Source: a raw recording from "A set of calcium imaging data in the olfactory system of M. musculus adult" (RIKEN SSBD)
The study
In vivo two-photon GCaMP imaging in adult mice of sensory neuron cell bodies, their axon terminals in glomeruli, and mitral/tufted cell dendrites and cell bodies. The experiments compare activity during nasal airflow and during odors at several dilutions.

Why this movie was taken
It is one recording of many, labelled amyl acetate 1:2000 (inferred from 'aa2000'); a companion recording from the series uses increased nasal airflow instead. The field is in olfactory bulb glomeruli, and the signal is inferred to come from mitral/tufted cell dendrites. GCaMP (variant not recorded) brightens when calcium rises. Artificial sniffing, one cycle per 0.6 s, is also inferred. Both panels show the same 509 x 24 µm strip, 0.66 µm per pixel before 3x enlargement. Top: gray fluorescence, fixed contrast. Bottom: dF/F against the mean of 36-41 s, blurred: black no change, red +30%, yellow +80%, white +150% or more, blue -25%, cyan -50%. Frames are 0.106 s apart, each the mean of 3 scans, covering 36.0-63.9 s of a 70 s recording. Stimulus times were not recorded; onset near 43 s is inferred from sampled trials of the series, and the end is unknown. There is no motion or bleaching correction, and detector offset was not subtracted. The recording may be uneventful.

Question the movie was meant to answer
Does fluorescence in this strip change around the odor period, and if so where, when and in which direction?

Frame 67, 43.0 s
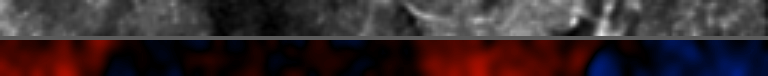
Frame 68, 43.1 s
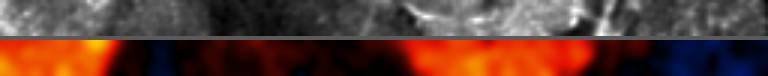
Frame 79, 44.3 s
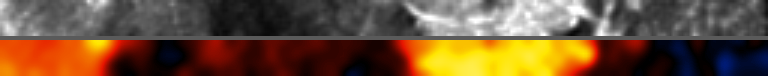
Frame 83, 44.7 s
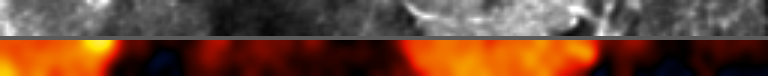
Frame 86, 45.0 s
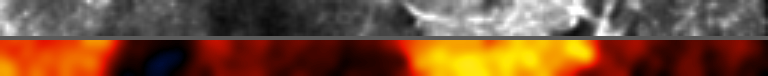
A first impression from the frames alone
Two glomerular territories respond to the same odor with opposite early dynamics: one adapts at once, the other builds over three sniffs. Seen: the far-end tufts peak at about 87% at 43.4 s and their later sniff peaks shrink (81%, then 65%). The other territory's peaks grow from about 54% (43.2 s) to 70% (43.8-43.9 s) and 84% (44.4 s) before falling. Both later settle to similar plateau peaks of about 30-35%. Established: adapting and facilitating glutamate inputs over successive inhalations are reported [PMC8059884]. Inference: a shared change in odor concentration or airflow cannot by itself make one territory grow while the other shrinks. The territories probably differ in receptor affinity, release dynamics, dendritic amplification or local inhibition. A high-affinity receptor adapting early beside a lower-affinity one still gaining drive is one testable picture. The similar plateau suggests a gain-setting process, though it could be coincidence in one trial.

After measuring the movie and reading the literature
One glomerulus adapts while its neighbor briefly holds
In one recording from one mouse, one smell-processing patch responded most to the first sniff of an odor and then weakened, while another climbed over three sniffs, a climb that could simply be steady responses piling up before the calcium signal fades.

This is one odor trial with no repeat, no other dilution and no known indicator decay, so nothing here shows that the pattern is reproducible. Within it, the odor excites two separated stretches of the strip, probably two glomeruli. The reader's numbers hold. The left territory peaks at 87, 80 and 64% over the first three sniffs, and the right at 54, 70 and 85% before falling to 70 and 59%. The gray panel gives the same order. By the third sniff, 28 of 28 right sub-boxes have grown and 16 of 16 left sub-boxes have shrunk, though the left decline at the second sniff is small and one box rises. There are no repeated frames, saturation is negligible, and mean lateral shift is about 0.1 micrometer or less. Focus cannot be checked directly. Averaging three scans per frame and blurring act alike on both territories and could not create opposite trends.

The word 'builds' needs care. Sniffs come every 0.6 s, before the signal has decayed. I modelled each sniff as a pulse of drive followed by exponential decay. With decay left free, three identical pulses are preferred in 28 of 28 right sub-boxes and in 0 of 16 left ones, and they fail on the left at all seven decay times tried. So falling drive on the left is robust within this model, and growing drive on the right is not required. It is not excluded either. At decays of 0.3 or 0.4 s growth fits the right better, the left alone fits best near 0.3 s, and the falling phases suggest a decay no longer than about 0.6 s.

The reader's inference that a shared odor or airflow change alone cannot explain both is sound as far as it goes: the left needs falling drive and the right does not. The cause (receptor affinity, release, inhibition) is untested. Similar plateaus, 27-40% and 28-34%, are not evidence for gain setting.

The only other movie uses airflow. There the left hardly responds and the right gives small falling peaks of 17, 13 and 10%, so the right's climb is not seen with every stimulus, though that response is weak.

The probable source paper was not readable; the file name suggests that it plots these trials. The phenomenon is already in print: PMC8059884 shows glomeruli in one field where the most sensitive adapts while others facilitate to the same odor, with mitral/tufted calcium following glutamate. PMC8578712 and PMC8474650 report related diversity. The finding is real in this trial but ordinary. What remains is a caution: at this sniff rate, rising peaks need not mean rising drive.

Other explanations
1. True growth of drive in the right territory (lower-affinity receptor, rising odor in the nose, recurrent amplification). For: preferred if decay is 0.4 s or less. Against: constant drive fits as well or better at 0.5-0.75 s and with decay free (28 of 28 sub-boxes). About 30%.
2. Odor arriving partway through the first sniff cut short the right's response. For: the right peaks earlier in the cycle than the left by about 0.13 s. Against: its first rise starts and peaks at its usual point in the cycle (trough 0.33 s vs usual 0.30-0.41 s; peak 0.05 s). Frames of 0.106 s limit this test. About 5%.
3. Motion or focus change. For: no axial check is possible. Against: small lateral shifts, flat tissue beside the left territory, all sub-boxes agree. About 2%.
4. Different indicator kinetics with the same drive. For: fitted decay differs (0.34 s left, 0.75 s right, free drives left and constant drive right). Against: constant drive fails on the left at all 7 decay times. About 3%.
5. A shared gain-setting process behind the equal plateaus. For: similar peaks near 30%. Against: two numbers from one trial, with detector offset not subtracted. Cannot be tested here.

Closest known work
Nearest: PMC8059884 (opened). Same - glomeruli in one field of view differ, with the most sensitive adapting and others facilitating to one odor; diversity across glomeruli, odors and concentrations; the dynamics index is highly correlated between glutamate and mitral/tufted calcium (r 0.87-0.90). Differs - glutamate sensor as the main signal, averaged trials, other odors, 2 Hz inhalation in the anesthetized set, first vs second-to-last inhalation compared. Left as new: only a per-sniff example with amyl acetate and the model caution about summation.
PMC8578712 (opened): same - adaptation and facilitation over inhalations; blocking postsynaptic activity reduces adaptation. Differs - glutamate imaging and pharmacology.
PMC8474650 (opened): same - diverse time courses across mitral/tufted glomeruli, including different glomeruli in one trial. Differs - mainly adaptation across repeated presentations.
PMC3610170 (opened): mitral/tufted calcium imaging with sniffing; the passage read does not report this pair.

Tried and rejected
- Local artefact within a territory: rejected, 28 of 28 right and 16 of 16 left boxes agree at the third sniff.
- Color scale or saturation: rejected, gray and color agree on order.
- Lateral motion: rejected, with a recovered control shift. The first motion script failed on a library argument and was replaced.
- First-sniff truncation: not supported by phase.
- Equal constant drive in both territories: rejected for the left at 7 of 7 decay times.
- Shrinking trough-to-peak rises (right 55, 38, 26, 19 points; left 83, 16, 18, 13): dropped as evidence against growth, because constant drive on a decaying signal also shrinks them.
- Model-free drive per cycle agrees at tau 0.5 s: left 1, 0.46, 0.40; right 1, 1.20, 0.95. At tau 0.3 s the right is 1, 1.30, 1.18.

